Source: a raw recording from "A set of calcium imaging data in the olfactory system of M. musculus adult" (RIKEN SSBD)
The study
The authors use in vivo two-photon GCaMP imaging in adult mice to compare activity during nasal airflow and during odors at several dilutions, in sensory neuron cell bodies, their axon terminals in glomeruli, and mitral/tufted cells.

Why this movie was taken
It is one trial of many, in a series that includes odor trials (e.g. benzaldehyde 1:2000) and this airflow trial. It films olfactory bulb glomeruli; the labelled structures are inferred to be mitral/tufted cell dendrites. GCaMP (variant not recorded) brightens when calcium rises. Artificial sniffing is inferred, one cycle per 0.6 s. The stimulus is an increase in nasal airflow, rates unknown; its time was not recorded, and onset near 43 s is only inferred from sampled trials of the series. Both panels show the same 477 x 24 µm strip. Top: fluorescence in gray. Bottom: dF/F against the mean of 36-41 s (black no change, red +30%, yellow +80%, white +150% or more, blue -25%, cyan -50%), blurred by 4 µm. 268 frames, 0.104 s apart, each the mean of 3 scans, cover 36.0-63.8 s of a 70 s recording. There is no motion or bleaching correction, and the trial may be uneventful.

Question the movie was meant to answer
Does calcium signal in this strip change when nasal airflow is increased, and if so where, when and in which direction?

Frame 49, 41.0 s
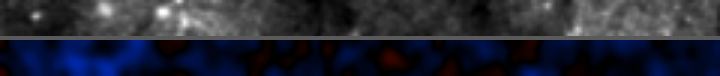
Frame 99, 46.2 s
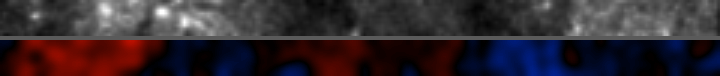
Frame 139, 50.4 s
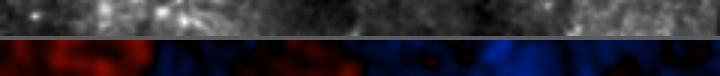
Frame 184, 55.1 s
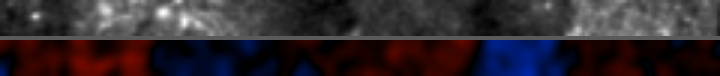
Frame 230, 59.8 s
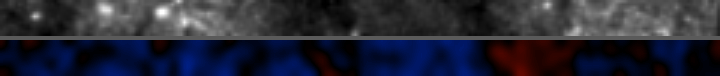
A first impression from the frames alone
Airflow moves the dim block's tonic calcium level up, then down, while the sniff-locked swing stays nearly constant (additive rather than gain change). Seen and measured in the notes: the swing is about ±8% before onset. It rides on a cycle average of about 24% with 32% peaks just after 43.4 s, then on about 4% by 48 s, and on about -9% (-16% to -4%) after 55.5 s. The kymograph shows fine cycling through all three states. A simple gain change in sensory input should scale the swing together with the mean. A near-constant swing on a moving level suggests two partly independent inputs: a phasic inhalation drive, and a slowly adapting tonic drive from receptor adaptation, external tufted cell excitability or presynaptic inhibition. The separation is my inference. GCaMP filtering and saturation could also hide a gain change.

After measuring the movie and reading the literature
Airflow shifts a glomerulus's level, barely its rhythm
In one presumed smell-relay glomerulus of one mouse, stronger nasal airflow briefly raised average calcium while the small calcium wave tied to each artificial sniff changed little; why this happens was not tested.

What could not be tested comes first: there is no second airflow trial, flow trace, indicator identity or input-side movie. Mechanism is therefore open, and everything below concerns one territory, one mouse and one airflow onset.

The dim block, G2, carries a rhythm at 1.67 Hz, the inferred artificial sniff rate; the fibre territory beside it hardly does. Before the stimulus it swings ±7.2%. At about 43.5 s its cycle average jumps by 19%, decays with a time constant of 2.3 s to about 1%, and after about 55.7 s falls to -8.5%. The rise is solid. About half of the fall is shared with the fibre territory, so only about 4% is specific to G2.

While airflow is on, the swing does not follow the mean: slope 0.003 over 9 windows, early/late ratio 1.01 ± 0.07, though only 4 sniffs fill the early raw count. It is not constant across states: +15% late in airflow (raw-sniff p 0.048) and -19% after offset (p 0.002). Over the whole trial swing and mean correlate, r 0.83, which a gain account can use.

A whole-drive gain with 15-50% driven baseline predicts an early/late ratio of 1.28-1.89, well above the measurement. The method can see the opposite case: G1 has a ratio of 1.34 ± 0.12 in the same trial, and loses 71% of its swing during odor. In the benzaldehyde trial G2 again rose with a ratio of 0.88 ± 0.08, but models there are indistinguishable by BIC and its phase shifted by about 25 degrees. So 1 of 2 sniff-locked territories looks additive under airflow.

Could processing produce it? Averaging 3 scans attenuates the rhythm equally in every state, so it cannot flatten ratios. The baseline normalisation includes detector offset, which scales mean and swing together. The colour decoding is unsaturated in G2 (largest pixel 0.28, below the 0.30 limit); the grey panel gives the same order but a somewhat larger early swing. The excerpt and missing motion correction leave slow drift, which affects the mean more than the rhythm. Indicator compression could hide a gain change, and swing proportional to total fluorescence is only about two standard errors away.

The nearest paper opened, PMC3398873, already separates tonic and sniff-locked components by flow in rat glomeruli; PMC3027679 found no significant change in slow LFP amplitude with flow in deodorized air. The likely source paper was not opened. What remains new is a single adapting flow-step example with a differing neighbour: a new case of a known kind.

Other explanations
1. Swing proportional to total fluorescence (baseline wholly active). For: predicted early/late 1.14 vs 1.01 ± 0.07, about 2 SE; BIC -205 vs -211. Against: odor trial 0.88 ± 0.08 vs 1.08. About 15%.

2. Gain change compressed by indicator saturation or diluted by a large tonic share. For: strongly saturating gain simulations give 0.080-0.09. Against: G3 in the same strip reaches mean +0.5 with swing 0.24; G2's own saturation is unknown. About 20%.

3. The stimulus adds steady flow to unchanged pulses. Untestable without a flow trace; it would place the additivity in the apparatus. It is compatible with the best explanation.

4. Movement or brightness. A 0.15 px shift gives 0.3% in G2 against a 20% grey-panel swing; the fibre territory barely has the rhythm. In-plane movement under 3%; axial movement was not measured, but G1 losing its rhythm in odor argues against it. Slow drift does account for up to about half of the post-offset dip.

5. Out-of-plane or neighbour light supplying one component: pattern survives in 4 of 4 sub-columns and after subtracting either reference, but is not excluded.

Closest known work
PMC3398873 (opened, passages): nearest. Anesthetized rat, simulated nasal flow, voltage dye: glomerular odor responses have a tonic part with a superimposed sniff-locked phasic part, which depend on flow rate and inspiration volume, respectively. Same: separable parts under controlled flow. Differs: odor responses, voltage dye, rat; no clean-air flow step in the passages read. Left as new: an adapting rise at a flow step with a steady calcium rhythm in one glomerulus, and a neighbour that behaves differently.

PMC3027679 (opened): deodorized air in rats; slow LFP rhythm amplitude not significantly changed at 200 or 800 ml/min (data not shown); mean M/T rate lower at low flow. Same: rhythm amplitude little affected by flow. Differs: LFP and spikes, no step response at a glomerulus.

PMC7378796 (opened, passages): baseline sniff-locking of mouse OSN and M/T calcium; no flow step in what was read.

PMC3610170 (opened, passages): fluorescence predicted by adding sniff-triggered responses to a baseline; odor, not flow.

PMC6306510, PMC6325545 (opened, passages): sniffing and M/T odor responses; no mean/swing separation in what was read.

PMC7335155 (opened, passages): OSN antagonism at constant airflow.

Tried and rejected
- In-plane motion as the source of the swing: rejected.
- Strictly constant swing across all states: not supported.
- Simple gain with a small driven baseline (10-30%): rejected for G2 in the airflow trial (BIC -137 to -186 vs -211); best for G1 at 30% (BIC -215).
- Full depth of the post-offset fall as specific to G2: rejected; about half is shared with the fibre territory.
- Odor-trial fibre subtraction: useless, because that territory responds to the odor.
- Exponential fit of G2's offset undershoot in the airflow trial: did not converge usefully.
- Grey panel as an independent measure: same order of states, gamma decoding slightly supralinear.
- Phase: G2 nearly steady in airflow (about 15 degrees after offset), G1 shifts about 30 degrees; no flow trace to interpret it.

